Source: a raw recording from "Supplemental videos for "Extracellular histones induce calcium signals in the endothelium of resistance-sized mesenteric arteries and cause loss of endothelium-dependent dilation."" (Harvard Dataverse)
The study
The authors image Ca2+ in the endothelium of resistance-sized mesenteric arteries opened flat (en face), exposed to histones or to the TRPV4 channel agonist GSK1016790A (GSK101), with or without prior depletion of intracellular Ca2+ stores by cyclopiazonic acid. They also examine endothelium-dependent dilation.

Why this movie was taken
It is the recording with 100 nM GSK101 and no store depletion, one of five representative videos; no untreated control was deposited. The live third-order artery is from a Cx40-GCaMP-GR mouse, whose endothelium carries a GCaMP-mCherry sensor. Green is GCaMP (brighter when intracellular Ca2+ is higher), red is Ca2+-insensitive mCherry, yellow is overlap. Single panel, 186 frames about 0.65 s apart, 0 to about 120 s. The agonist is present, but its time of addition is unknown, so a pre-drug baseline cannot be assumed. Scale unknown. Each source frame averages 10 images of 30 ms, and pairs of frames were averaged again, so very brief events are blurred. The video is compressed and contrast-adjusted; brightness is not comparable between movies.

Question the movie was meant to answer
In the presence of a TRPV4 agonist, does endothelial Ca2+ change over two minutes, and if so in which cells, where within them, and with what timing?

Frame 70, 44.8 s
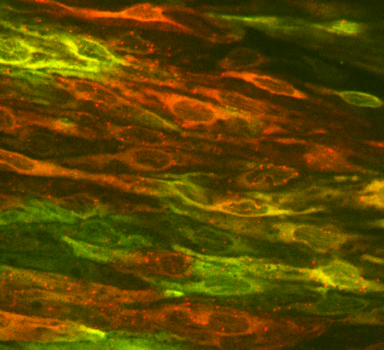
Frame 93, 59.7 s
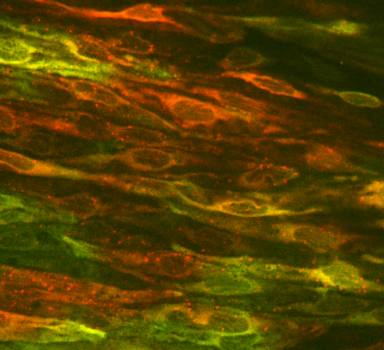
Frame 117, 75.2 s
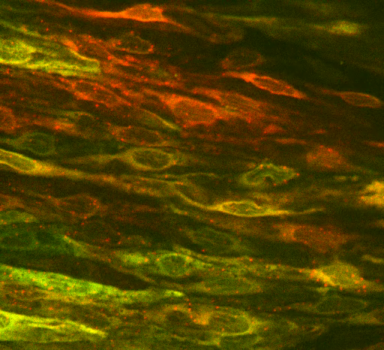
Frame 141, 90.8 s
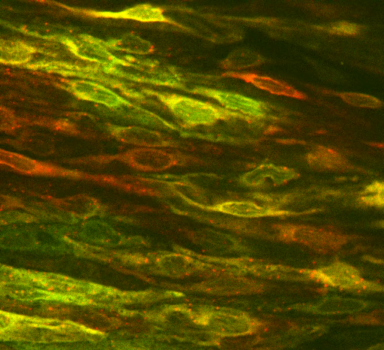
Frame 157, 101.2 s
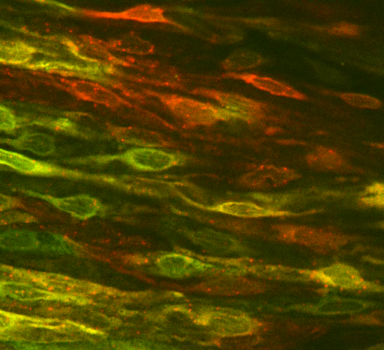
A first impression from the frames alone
The tapered cell keeps a 12-18 s rhythm although its starting end and its leading neighbour change. Its rises begin near 32, 47, 60, 72, 85.5, 100.4 and 118.5 s. The first two start in the arm, and the first stops at the nucleus. Later ones start at the nuclear end. A neighbour leads at 60, 72 and 85 s; at about 100 s the tapered cell leads, and that neighbour is only weakly raised afterward, near 105.7 s; at 118.5 s the neighbour stays low. A rhythm that outlasts changes of trigger suggests that this cell's own recovery, such as store refilling or IP3-receptor recovery, sets when any small input succeeds. That is inference; a roaming network pacemaker is the alternative.

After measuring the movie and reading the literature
One artery cell keeps time despite switching starts
In an artery lining treated with a calcium-channel opener, one cell fired seven calcium waves 12 to 18 seconds apart, two starting at one end and five at the other, but whether the cell itself or its neighbours set this timing cannot be told.

The tests that would decide cause, IP3 uncaging, ER Ca2+ imaging and uncoupling, cannot be run on a video, and the test of clock-like regularity came out unconvincing. With a dead time of 6 s and selection among 18 clusters, so regular a cell would arise with p 0.07; with 8 s, 0.34. The regularity also vanishes when small rises are counted.

TRPV4 agonists let Ca2+ into endothelial cells and recruit store release as waves within and between cells; this is established in mesenteric artery. Here one tapered cell makes seven large rises at its nucleus, 12.3-17.6 s apart (mean 14.1, CV 0.14). Two of seven run from the arm and five of seven from the nuclear end, in all 30 fits for each. The neighbour leads three of seven, above chance (p 0.021), follows one, and is silent at the last. The red channel, drift and saturation do not explain this. Frame averaging can hide fast triggers but cannot create these intervals or opposite directions.

Corrections matter. The neighbour's wave near 103 s is normal in size and enters from its far side. An arm event at 65 s was missed; counting it, the arm is irregular (CV 0.36). The neighbour's 43.5 s wave stops at the tapered cell's right margin.

Recovery by segment fits two truncations: the 65 s wave dies where the cell fired about 6 s before, and the 73 s wave where the arm fired 8-9 s before. A single whole-cell refractory period does not fit, because the arm re-fires within 5 s. Against recovery as the whole story, the first wave fades at the nucleus with no earlier spike, and amplitude does not increase with preceding interval across cells.

Neighbour triggering is a serious rival. A touching cluster rises within 2 s before four of seven onsets, though that is not above chance (p 0.14), and an overlying arm brightens before the lone-looking 118 s wave. Hence 'rhythm independent of trigger' is not shown. A field-wide pacemaker is weak (p 0.065).

One other cell switches its start end, irregularly; none of three other movies repeats the combination. Initiation at either end under this agonist is already in print (PMC6692577). What is left is one cell's record of interval, start end and neighbour together. Store-depleted movies lack regular whole-cell trains, in single recordings.

Verdict: the waves and the switch are seen in one cell; what sets the timing is untested. The source paper could not be read.

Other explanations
1. Local coupling, about 30%. For: neighbour leads 3 of 7 rises above chance (p 0.021 and 0.029) with a similar period (16.1, 11.7, 13.5, 17.8 s; mean 14.8, CV 0.18). A touching cluster rises within 2 s before 4 of 7 nuclear onsets, rise 1 included; one of these clusters (166,248) may be the tapered cell's own edge. A cell above the arm (104,233) rises at 32.8 and 43.8 s, near both arm-started waves. The responder's arm brightens from about 112 s, 104 to 139 grey levels, before the 118 s wave. Against: 4 of 7 is not above shift (2.12 expected, p 0.14); rises 2, 6 and 7 have no detected lead within 2 s.
2. Chance regularity among many cells, with ordinary dead time and random triggers, about 20%. For: CV test above; rank lost at low threshold. Against: pooled-interval draw p 0.0013, about 0.024 over 18 clusters; dead time 3.5 s gives family-wise 0.010.
3. Roaming network pacemaker, about 8%. For: field bursts; coincidence beyond 60 px 114 against 91, p 0.065. Against: beyond 120 px p 0.14.
4. Artefact of drift, compression or averaging, under 2% for the spikes; optical overlap remains possible at the right margin only.

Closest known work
Nearest opened: PMC6692577 (passages, not figures). GSK1016790A (20 nM) in mesenteric endothelium gives local events, then store- and IP3-receptor-dependent waves within and between cells at 0.05 Hz; Figure S4 legend: local events initiate at either end of a single cell; discussion: IP3 receptors must become refractory. Same: agonist, tissue, two-ended initiation, intercellular waves, similar tempo, proposed refractoriness. Left as new: one cell's interval series recorded while the starting end of its full waves and its leading neighbour change; not found in the passages read.
PMC10754692 (opened): model and HEK data, intervals lengthen through store depletion, CV set by recovery (0.17-0.94 across cell types); our 0.14 from six intervals is of the order of the lowest. No start sites, not endothelium.
PMC11213468 (opened): TRPV4 Ca2+ oscillations at the downstream end of flow-aligned endothelial cells; a fixed end.
PMC12243451 (abstract opening only): regenerative IP3 signals between native endothelial cells.
PMC2917103 (abstract opening only): Ca2+ spikes as random sequences.

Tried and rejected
Clock-like regularity: not significant with dead time of 6 s or more and selection, and lost at low threshold. Smaller events after short intervals: none across cells. Field-wide clock: not significant. Whole-cell 12 s dead time: excluded by the 65 s arm event. Touching clusters leading every rise: 4 of 7, p 0.14. Tapered cell triggering the neighbour at 102 s: that wave enters from the far side. End switching unique to this cell: the lower-left cell runs left to right at 46-48 s, right to left at 73 and 86-88 s, from the left again at 97 s. Matching case in the histone movie: start end unresolved.

